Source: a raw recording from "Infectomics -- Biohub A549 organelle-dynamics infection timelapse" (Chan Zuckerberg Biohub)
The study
Live A549 human lung adenocarcinoma cells carrying fluorescent reporters were imaged over time on Mantis, a combined label-free and light-sheet microscope. Three conditions were filmed with this marker, 81 fields each: uninfected (well B2), dengue virus at MOI 5 (B3) and Zika virus at MOI 5 (B4).

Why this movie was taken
It is one of the dengue fields (well B3) in a systematic collection, not chosen for what it shows. Left: fluorescence, green = CAAX-mScarlet (plasma membrane), magenta = H2B-IFP (nucleus). Right: label-free phase of the same field, one plane. No channel reports which cells are infected. 11 frames, 120 min apart, from 5 to 25 h after infection (taking the archive's 'hours post perturbation' as the first frame); 0.260 µm per pixel. Fluorescence is a projection that may not span the cells' whole depth, shown at gamma 0.7 with fixed contrast; the brightest parts can saturate. Bleaching, drift and focus are uncorrected. Fields of one well can overlap, so they are not independent replicates.

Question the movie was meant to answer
How, if at all, do the shape, membrane, nuclei and number of cells in a dengue-exposed field change over this period, to be compared with uninfected and Zika fields?

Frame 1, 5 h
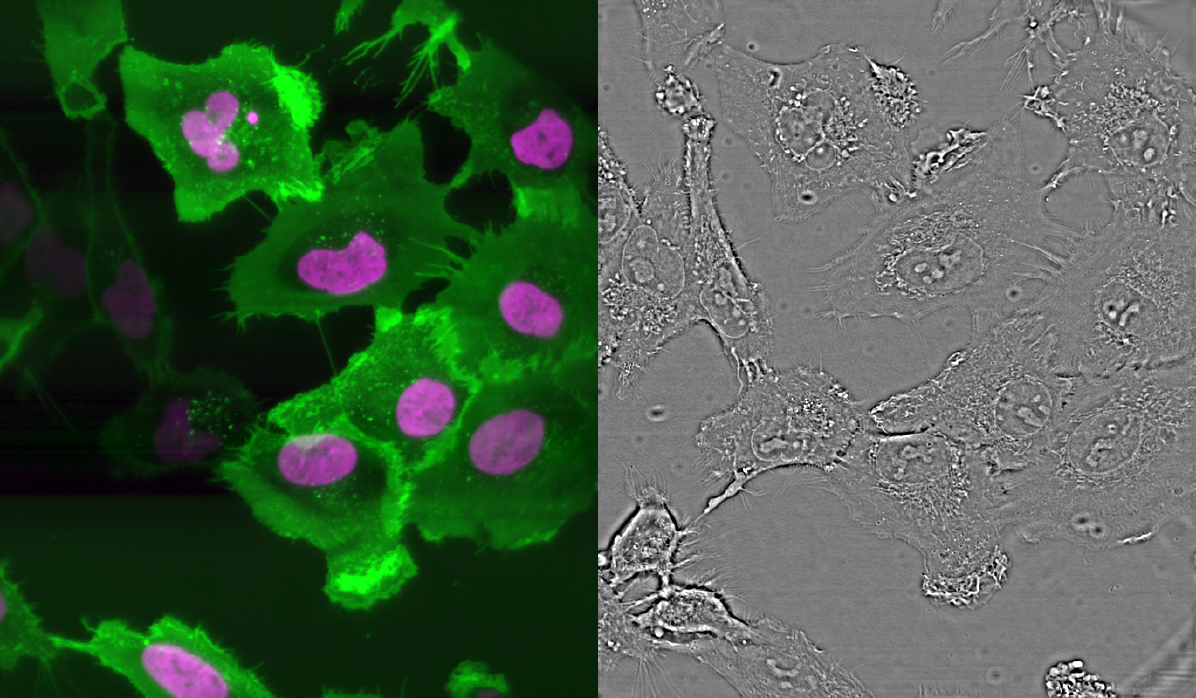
A549 cells are migratory lung carcinoma epithelial cells. CAAX-mScarlet, lipid-anchored to the inner face of the plasma membrane and to some internal membranes, outlines each cell, while H2B-IFP sits in chromatin and reports nuclear shape, division or condensation. From other work, dengue enters by endocytosis, releases its RNA from acidified endosomes and replicates on remodelled ER. The movie asks whether this exposure alters cell form, nuclei or survival, since no marker shows which cells are infected.

At 5 h most cells are well spread and motile. They make loose contacts, and several push up ruffled, CAAX-rich margins; others carry fine spikes, probably filopodia or retraction fibres, and thin strands bridge some gaps. Two compact, refractile cells near the left edge, joined by a short bridge and fringed with retraction fibres, are probably daughters of a recent division, though neither shows H2B. At the lower edge a cut-off cell is covered in CAAX-bounded blebs beside a dim, smooth nucleus, so blebbing without condensed chromatin is already present. CAAX puncta cluster beside several nuclei, probably endosomal or Golgi membrane. Most nuclei are smooth ovals, but one cell has a multilobed nucleus and a separate H2B body, probably a micronucleus. That suggests an earlier faulty division, common in cancer lines, and need not reflect virus. Some cells seen in phase are faint or missing in fluorescence, from uneven illumination or low expression, so dimness alone does not mean damage.

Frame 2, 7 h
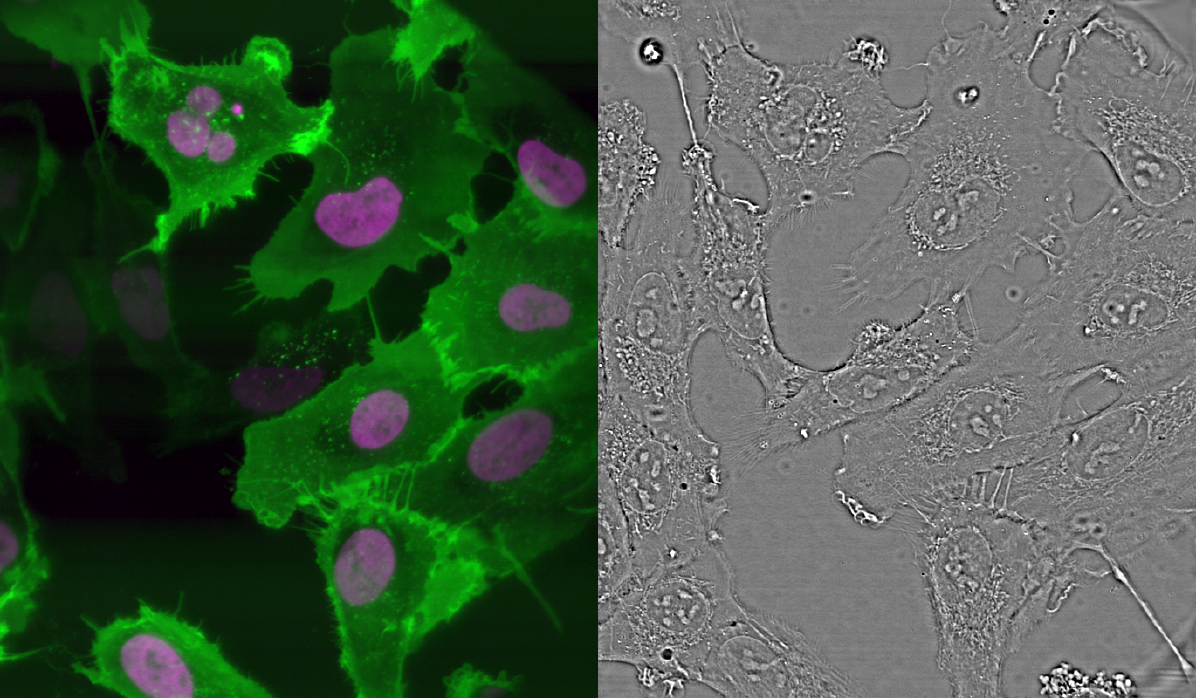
The cells are actively migrating and rearranging their contacts, with no sign of new injury. The lower cell that had ruffled at its free edge has crawled away from its neighbour and lengthened, leaving parallel strands across the opened gap, probably retraction fibres still held by adhesions. That neighbour now extends a broad lamella with a ruffled tip. The indented-nucleus cell has spread away from its spiky trailing edge, while the dim, puncta-rich cell has moved up against the group, its puncta still clustered by the nucleus. Ruffles vanished and re-formed elsewhere within two hours, as expected of cycles of actin-driven protrusion and retraction.

The compact pair near the left edge has flattened: its place is taken by broad, adherent cells with distinct nucleoli in phase, supporting respreading after a recent division.

The multilobed nucleus now appears as three rounded bodies, with the probable micronucleus persisting. The lobes may have separated or merely rotated, but this cell remains adherent and its main lobes are not condensed, arguing against apoptotic fragmentation. No rounded mitotic cell or new death is visible, and motility alone does not reveal infection.

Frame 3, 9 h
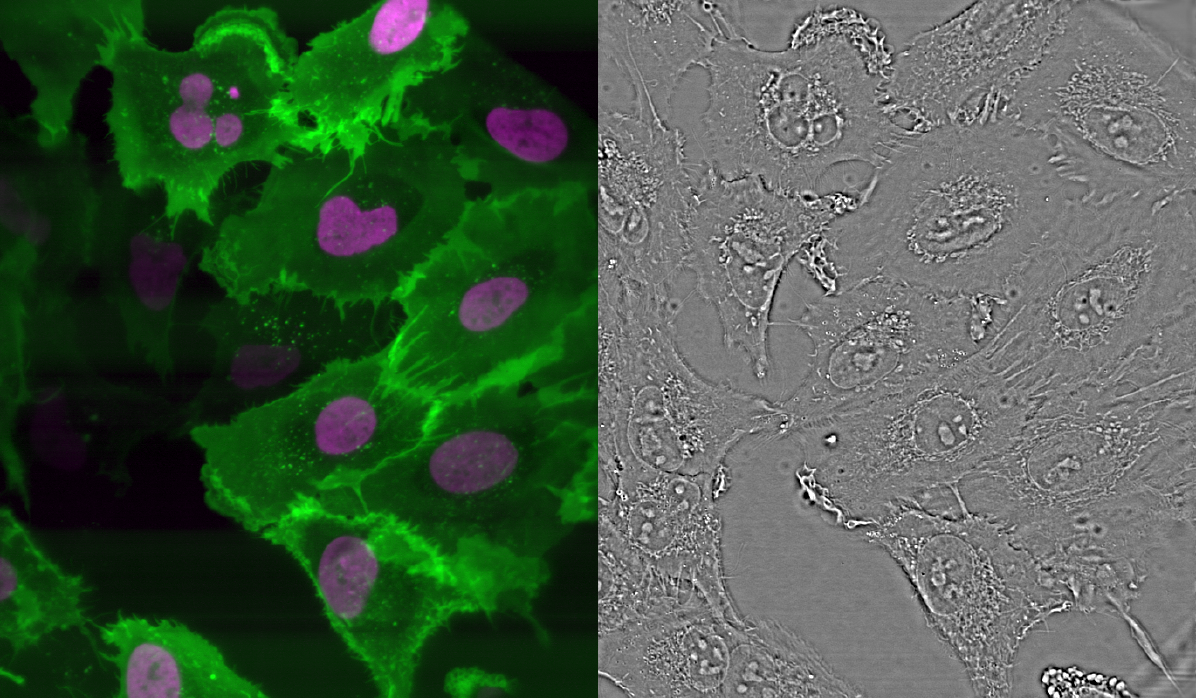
The cells are spreading and closing gaps into a more continuous sheet. The lower cell that had crawled away has rejoined its neighbour, erasing the gap and its strands, while the puncta-rich cell has flattened into the space among its neighbours. A bright cell has moved in from above, forming a spiky, CAAX-rich border with the multilobed cell, which now raises a broad curved ruffle at its free edge. The right-hand cells share a contact crossed by straight strands, probably filopodia or membrane folds at overlapping margins.

The indented nucleus covers about a fifth less area in projection, and its cleft looks sharper, though its overall elongation has not changed. Rotation or pressure from cytoskeleton and perinuclear organelles could explain this; its chromatin is not condensed. The three lobes and probable micronucleus persist in a well-spread cell, favouring a lasting nuclear abnormality over apoptosis. No division or new death is visible. If dengue is replicating here, it has not visibly impaired adhesion or motility.

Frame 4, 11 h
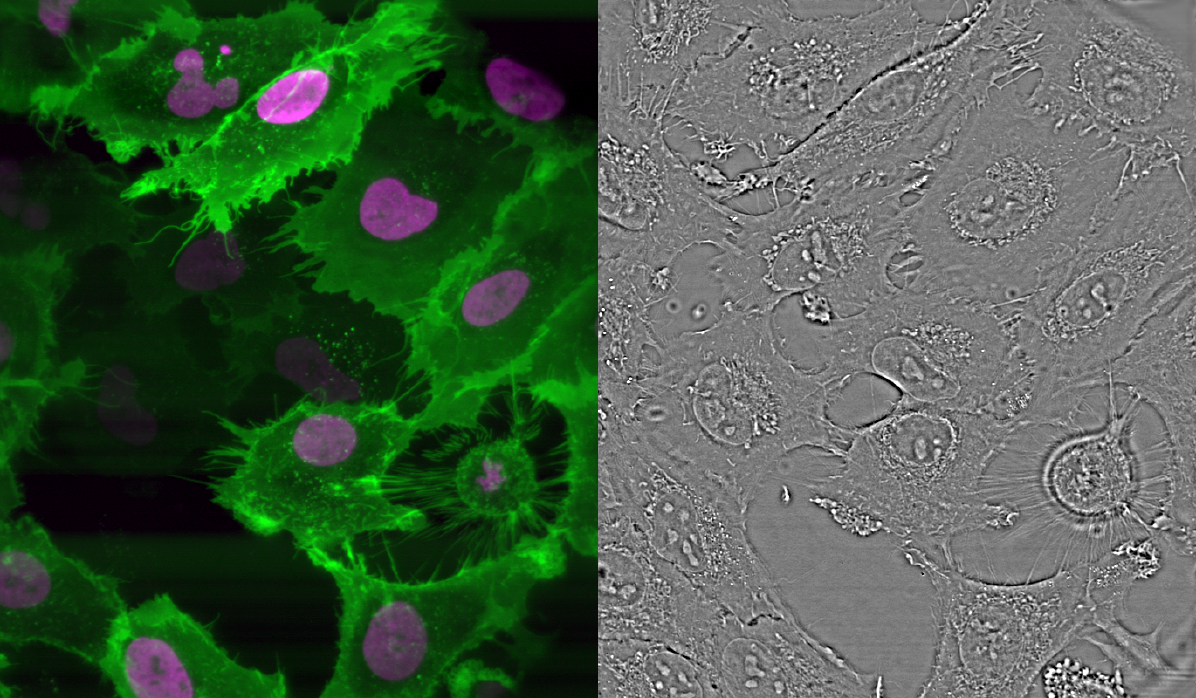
A cell has entered mitosis, the first here with visibly condensed chromosomes. The well-spread lower-right cell with a large oval nucleus has rounded up, and its H2B has condensed into a small, irregular central mass, probably prometaphase chromosomes. Its radial CAAX-positive strands are retraction fibres, left as the cell pulls in while remaining anchored at its old footprint. In other mitotic cells, adhesion disassembly and RhoA-driven cortical tension produce this rounding. The lack of blebs or scattered chromatin globules argues against apoptosis. Cell-cycle entry here does not show whether this cell is infected.

The bright upper cell has slid along the multilobed cell and lengthened, raising a membrane ridge across its nucleus and extending long, curved filaments from its lower end. The multilobed cell's bodies now look joined, so the earlier apparent separation was probably a matter of viewing angle. The indented nucleus has rounded, its cleft shallower, supporting reversible deformation or rotation.

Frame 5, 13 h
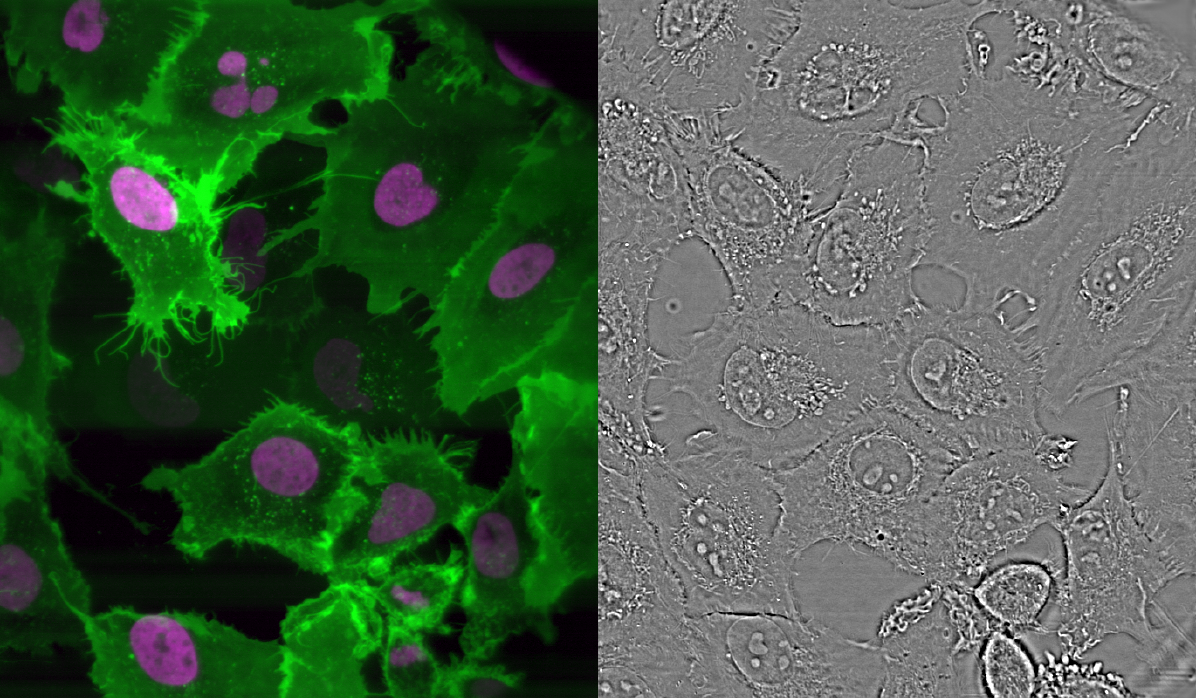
The dividing cell has probably completed mitosis, and a second division is finishing beside it. Two smaller, spread cells now occupy the area below the mitotic cell's old site, their decondensed H2B and visible nucleoli fitting daughters in early G1. Just below, two rounded cells lie close together, each with a small, compact H2B mass, fitting telophase or cytokinesis. They replace the interphase cell that was there at 11 h, so that cell probably entered and nearly completed mitosis in between. With two-hour gaps lineage is inferred, and the pairs' parents could be swapped. Division shows that at least some cells in this exposed field still cycle, whether or not infected.

The bright upper cell has crawled and turned away from its former site, trailing a membrane tether toward its neighbours and extending long, curling filaments, probably filopodia or retraction fibres. The multilobed cell's bodies again look nearly separate, apparently linked by a thin H2B strand, and its cytoplasm remains spread. No death is evident.

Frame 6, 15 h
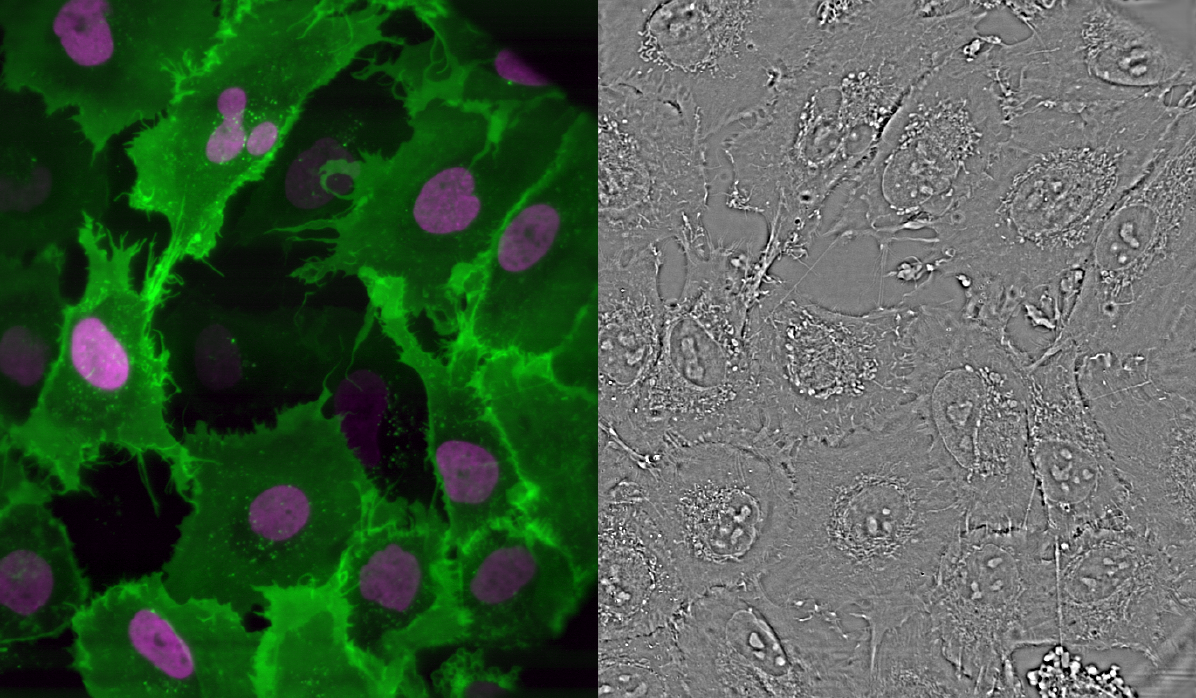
The second division has probably finished, since no rounded cells remain. Four daughters of the two divisions should lie near the lower edge, but only three spread cells with decondensed H2B and distinct nucleoli are there, fitting adhesion reassembly in early G1. One daughter may have left the view, and which cell belongs to which pair cannot be told.

The bright cell has crawled down and away from the multilobed cell and broadened at its front. It moved toward the side that bore curling filaments, favouring filopodia over retraction fibres there. Parallel CAAX-rich strands still join the two cells, and the multilobed cell tapers toward them, suggesting a contact under tension. A neck connects two of its lobes while a third looks separate; the micronucleus is no longer distinct.

The indented-nucleus cell extends a lamella over a dim neighbour. At the lower edge, the refractile granules are CAAX-bounded blebs on a cut-off cell, present since 5 h. Its dim nucleus is smooth and uncondensed, so this is long-lasting blebbing rather than a death in progress; elsewhere cells remain adherent.

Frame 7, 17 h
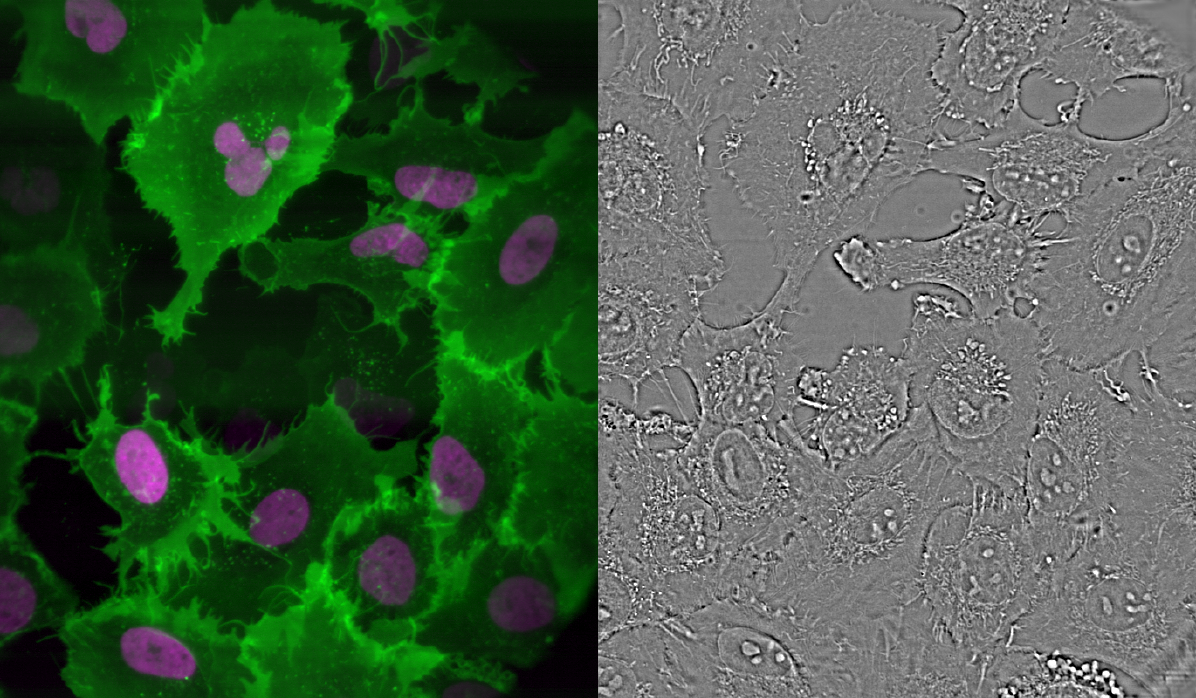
Two cells have probably divided since 15 h. Two smaller cells replace the indented-nucleus cell, each with an elongated, decondensed nucleus and several small round nucleoli, fitting early G1 daughters; the dim neighbour it overlay has moved up and does not account for them. The lower daughter is reaching into the gap, its tip a thickened, CAAX-rimmed ruffle, as expected of cells respreading after mitosis. The dim central cell has probably divided too: two compact, granular cells with several nucleoli now flank its site, each with its own faint H2B nucleus where there was one, while its dim neighbours are all still present.

The bright cell has pulled away from the multilobed cell, and their shared strands are gone. The multilobed cell has spread broadly, leaving a tapered tail with a spiky foot, probably a remaining adhesion. Its lobes are clustered and uncondensed, again arguing against apoptosis.

Bare substrate has opened between cells, more plausibly through rounding and migration than cell loss. The cut-off cell at the lower edge is still blebbing beside an uncondensed nucleus.

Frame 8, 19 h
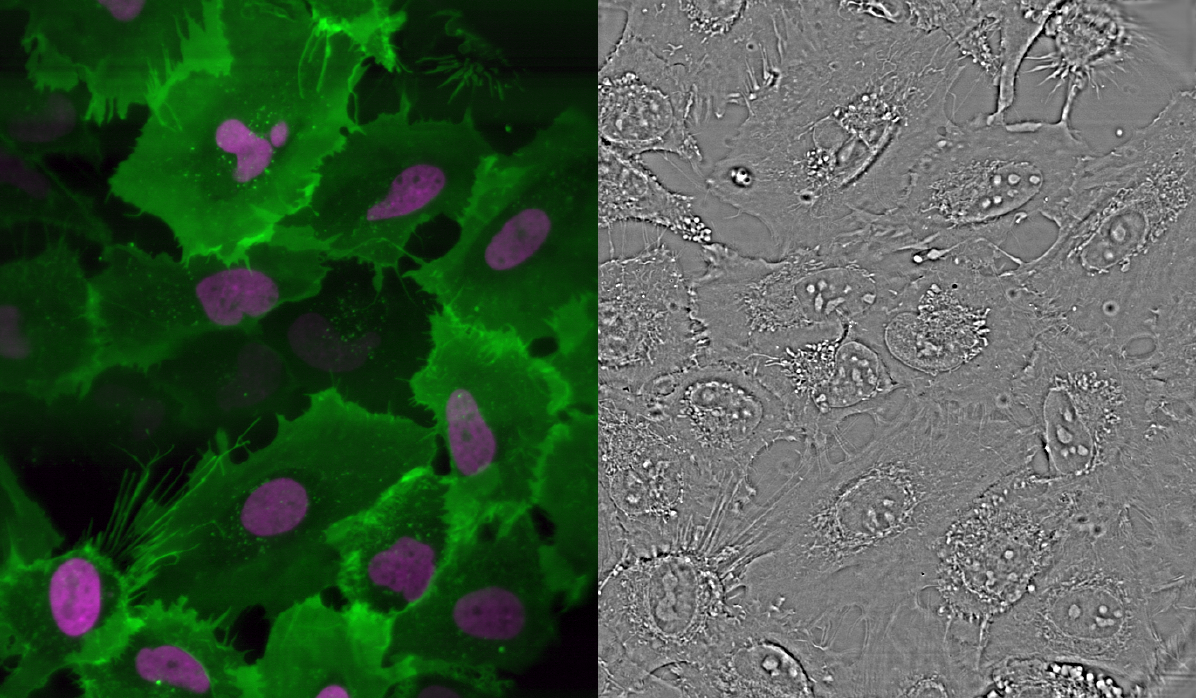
The sheet is closing its gaps as the recently divided cells respread and migrate. The lower probable daughter has crawled into the space below the multilobed cell and flattened against its neighbours, supporting the early-G1 reading. The multilobed cell has withdrawn its tapered tail and broadened, so that last adhesion probably released; its nuclear bodies remain uncondensed. The brightest-H2B cell has moved down and away, leaving long, parallel CAAX-rich strands toward its former site, probably retraction fibres, while its neighbour has spread into the vacated area.

Nuclei are deforming: the daughter's is notched and a lower-right cell's has become irregular. The puncta-rich cell keeps the indented, kidney-like nucleus it has shown on and off since 5 h, its CAAX puncta again gathered in the hollow. Perinuclear organelles may be pressing there. In other work flaviviruses gather host ER into perinuclear replication compartments (PMC10754076), which might add to such pressure, but the indentation was present from the start here, so it does not identify infection.

At the upper right, a dim cell has contracted amid radial fibres, possibly rounding for mitosis, but its H2B is too faint to tell. No new death is evident.

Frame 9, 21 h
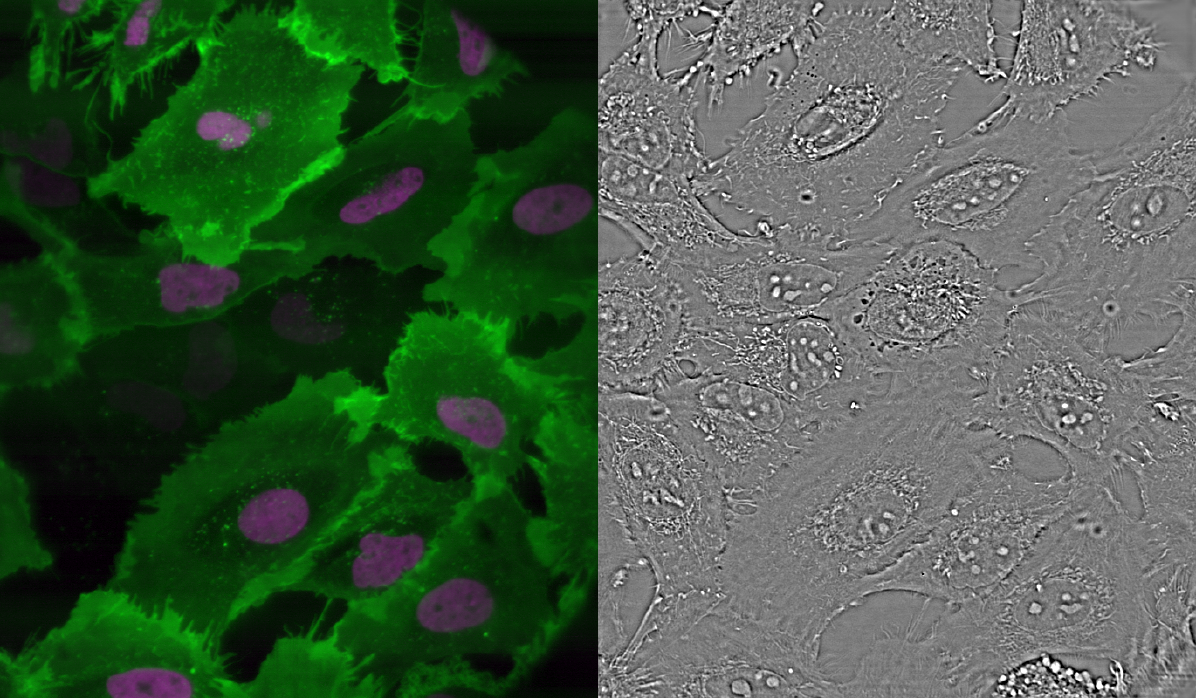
The sheet is redistributing around a departing cell rather than losing area. The brightest-H2B cell is gone from the lower corner; it was already crawling toward the field edge, so it most likely left the view. Its long retraction fibres are also gone, and the large neighbour has advanced into the freed area behind a finely serrated margin, while a gap has opened below it.

Nuclear shape keeps fluctuating: the probable daughter's notch has nearly flattened, whereas the lower-right cell's nucleus has become more lobed. The puncta-rich cell keeps its kidney-shaped nucleus, with CAAX puncta in the hollow. In phase, coarse granules crowd it and a few small clear vesicles have appeared around the granular zone, the first sign of organelle swelling there. Crowded perinuclear organelles could sustain that indentation; infection is one possible cause, not established here.

The multilobed cell stays well spread, though its H2B bodies look more compact, perhaps by rotation. A spread interphase cell occupies the upper-right site of possible mitotic rounding, but its identity is uncertain. The cut-off cell at the lower edge is still blebbing beside an uncondensed nucleus, which argues against reading it as a death.

